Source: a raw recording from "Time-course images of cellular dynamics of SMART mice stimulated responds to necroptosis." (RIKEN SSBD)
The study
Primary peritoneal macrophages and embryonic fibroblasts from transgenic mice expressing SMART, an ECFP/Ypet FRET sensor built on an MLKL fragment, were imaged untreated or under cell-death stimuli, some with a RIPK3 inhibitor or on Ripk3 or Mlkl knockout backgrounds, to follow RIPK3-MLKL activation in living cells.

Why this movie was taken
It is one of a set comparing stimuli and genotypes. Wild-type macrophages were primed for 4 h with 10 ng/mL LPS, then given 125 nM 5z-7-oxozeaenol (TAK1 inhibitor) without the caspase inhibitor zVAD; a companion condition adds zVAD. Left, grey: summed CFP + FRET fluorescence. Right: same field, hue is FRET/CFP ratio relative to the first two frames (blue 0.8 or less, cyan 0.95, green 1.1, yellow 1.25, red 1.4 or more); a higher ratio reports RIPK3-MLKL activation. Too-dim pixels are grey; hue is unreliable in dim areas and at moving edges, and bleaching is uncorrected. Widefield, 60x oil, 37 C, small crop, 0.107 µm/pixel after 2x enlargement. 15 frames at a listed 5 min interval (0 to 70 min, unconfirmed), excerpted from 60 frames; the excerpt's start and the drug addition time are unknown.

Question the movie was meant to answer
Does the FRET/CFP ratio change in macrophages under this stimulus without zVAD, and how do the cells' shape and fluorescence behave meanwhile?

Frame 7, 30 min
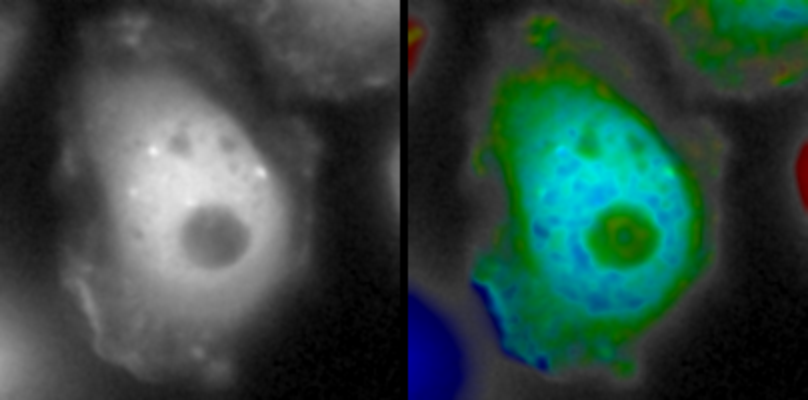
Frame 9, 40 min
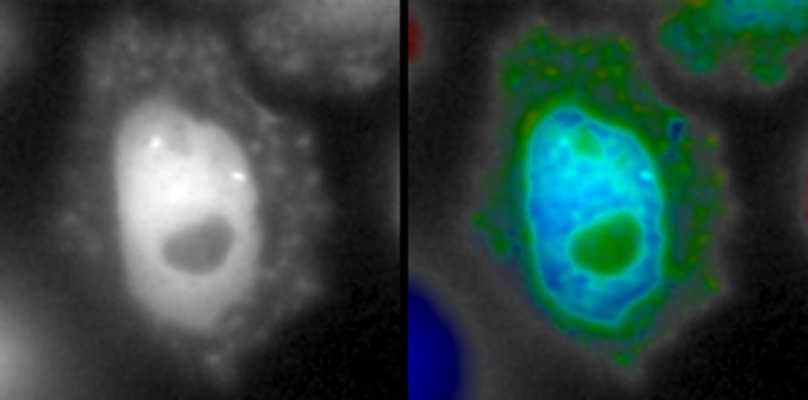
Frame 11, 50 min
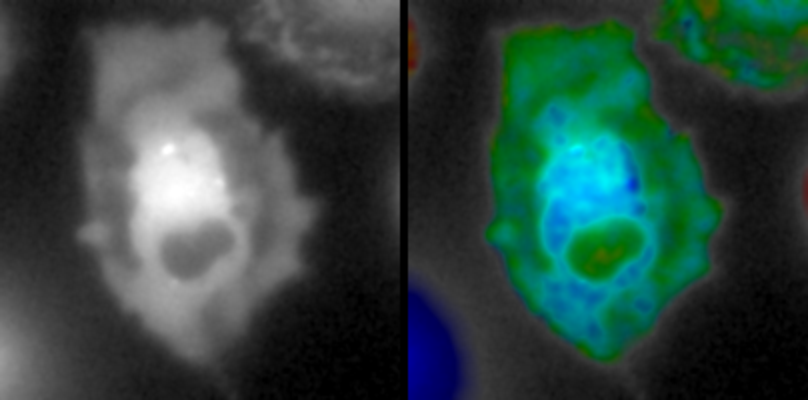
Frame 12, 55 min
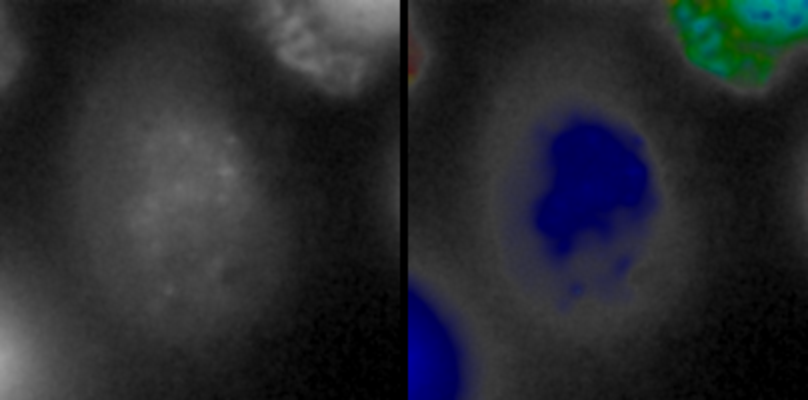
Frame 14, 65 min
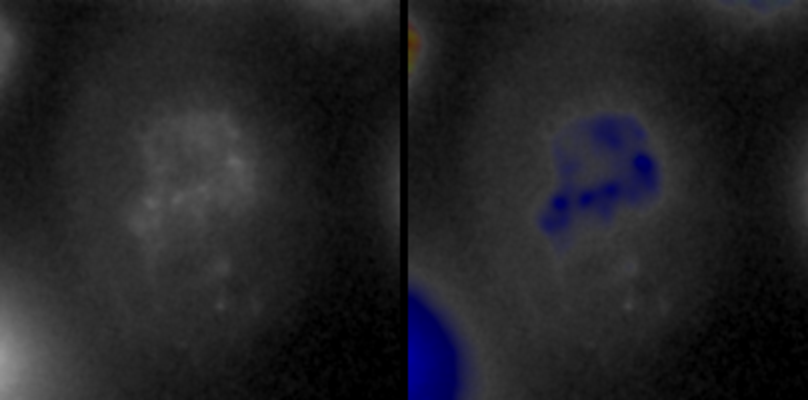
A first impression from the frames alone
The margin fills from scattered dots to lumps to a continuous sheet in the 15 min before lysis. Seen: at 40 min the thin skirt carries discrete small sensor-filled dots. At 45 min rounded lumps and folds line the rim, separated from the core by a dimmer trough. At 50 min they are nearly confluent, with squared-off corners at the end away from the nucleus, and the cell is empty at 55 min. The notes record cytosol moving to the margin, but not that filling is multifocal and strongest at the rim instead of advancing as a front from the core. Known from other work: blebs and osmotic swelling can inflate cell margins before lysis. Inference: this could be many small blebs or swollen folds inflating and merging under internal pressure, a sublytic phase of membrane injury and repair. Renewed actin ruffling is the main alternative.

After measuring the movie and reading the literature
Cell edge fills in lumps just before bursting
In the one whole dying macrophage in this movie, fluorescent cell content shifted from the centre into the thin edge, first as separate lumps and five minutes later as a smoother sheet, and by the next picture the cell had emptied; neither of the two other dying cells looked at did this.

The mechanism cannot be tested here: this file has no volume, dye, calcium or actin signal, and one picture every five minutes. What follows is one whole cell. Neither of two other dying cells looked at did the same: a partly visible neighbour retracted before it was lost, and the zVAD-movie cell emptied its margin and rounded up.

A spread macrophage keeps most of its cytosol in a thick body. In this cell that division breaks down shortly before lysis. Between 40 and 45 min a ring around the body loses as much sensor as the margin gains, and the total hardly changes. So content moved outward without bulk escape. Holding the outline fixed, the margin share rises from 0.27 to 0.36, higher than in any earlier frame. By 55 min the cell is empty.

The lumps are real. At 45 min more than half of the edge sectors show a dim belt between rim and body, against at most 21% earlier, and patches are several times larger than the earlier dots. At 50 min the margin is smooth.

Much of the sequence does not hold. Dotted margins were present from the start. Dots cannot be linked to lumps, or lumps to the sheet, clearly above chance. Filling does not continue after 45 min: in a fixed outline the share falls back to 0.32, so the last step is evening out, not more filling. A bright edge is not new either; frames 1-4 were as bright, when the cell was narrower. Five-minute excerpting could hide a quick outward flow that left the belt behind. Widefield projection mixes thickness with concentration and adds haze from the body, but would not create lumps and a belt; focus was steady.

The best reading, inferred at about even odds, is pre-lytic swelling in a cell dying by a lytic, non-necroptotic route. The sensor ratio does not rise. The nearest paper, PMC6294780, reports pyroptotic macrophages swelling from about 13 min before rupture while attached. Against it, the outline does not grow, and body contraction could push content out without water entry. A last round of ruffling also remains possible. Merging blebs under membrane repair is untested and has little support.

What remains new is a lumpy stage with a dim belt in one cell. I did not find it in the source passages read or in searches.

Deciding test: fast confocal volumes with membrane, actin, calcium and dye-entry signals, in Gsdmd-/- and Ninj1-/- macrophages or with glycine.

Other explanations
1. Contraction of the body or cortex, or flattening, pushes cytosol outward without volume gain: about 25%. For: bright-core area 225 to 152 µm2, a dim belt, conserved total, no growth in area. Against: the smooth 50 min margin; not decisive.

2. A last burst of actin ruffling: about 15%. For: ruffles are common in frames 1-8, and the left margin at 35 min was as bright (0.31) as the 45 min lumps. Against: no earlier frame has a dim belt in more than 21% of sectors, and the margin ends smooth.

3. Many small blebs merging, with membrane injury and repair (first reader): about 7%. For: lumps of about 5.6 µm2 are bleb-sized. Against: no spherical bleb is tracked and positions do not persist clearly above chance. Repair is untested.

4. Focus, averaging or display artefact: about 3%. Widefield projection adds haze from the thick body and cannot separate thickness from concentration; it could exaggerate the margin level in early frames but not make lumps and a dim belt. Neighbour texture index is steady, 0.0080 to 0.0084, and saturation is under 0.13% in frames 9-11.

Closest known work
Nearest: PMC6294780 (opened in passages), confocal imaging of macrophage pyroptosis. Same: swelling starts about 13 min before rupture, cells stay attached, protein is lost at rupture; necroptotic cells round up. Differs: inflammasome stimuli, membrane stain, blebs with rupture. Left as new: only the lumpy stage with a dim belt between rim and body, in one cell.

- PMC5682879 (opened in passages): tdTomato macrophages at 75 s; movement stops, rounded extrusions swell, then lysis. Differs: RodTox stimulus, no lumpy-to-smooth stage in the passages read.
- PMC11695261 (opened in passages): filopodia erupt minutes before pyroptotic rupture. Differs: filopodia, not filling.
- PMC8293990 (opened in passages): osmotic pressure and blebbing in pyroptotic astrocytes. Differs in cell type.
- PMC6203740 (opened in passages): release modes in necroptosis with ESCRT-III; bears only on the repair idea.
- PMC12177065 and PMC4574455 (not opened; abstracts): TAK1 inhibition triggers caspase-dependent death.

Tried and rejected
- Tracking dots into lumps by position correlation with shifted nulls: no clear link. The same test gave r = 0.44 (null maximum 0.38) for frames 6-7, so it can detect persistence.
- Automatic nuclear area: segmentation merged with other regions after frame 6; discarded.
- Focus change and saturation: rejected.
- "Nearly all-round brightness is new": rejected, since frames 1-4 pass the same cut in 70-80% of sectors.
- "The margin keeps filling from 45 to 50 min": rejected in a fixed outline; the rise with a moving outline partly reflects the shrinking outline.
- Straight exclusion lines cut the outline near neighbours; those sectors were left out of sector counts. Means for frames 1 and 3 were undefined in a check.
- No paper describing the lumpy stage appeared in 9 further searches.

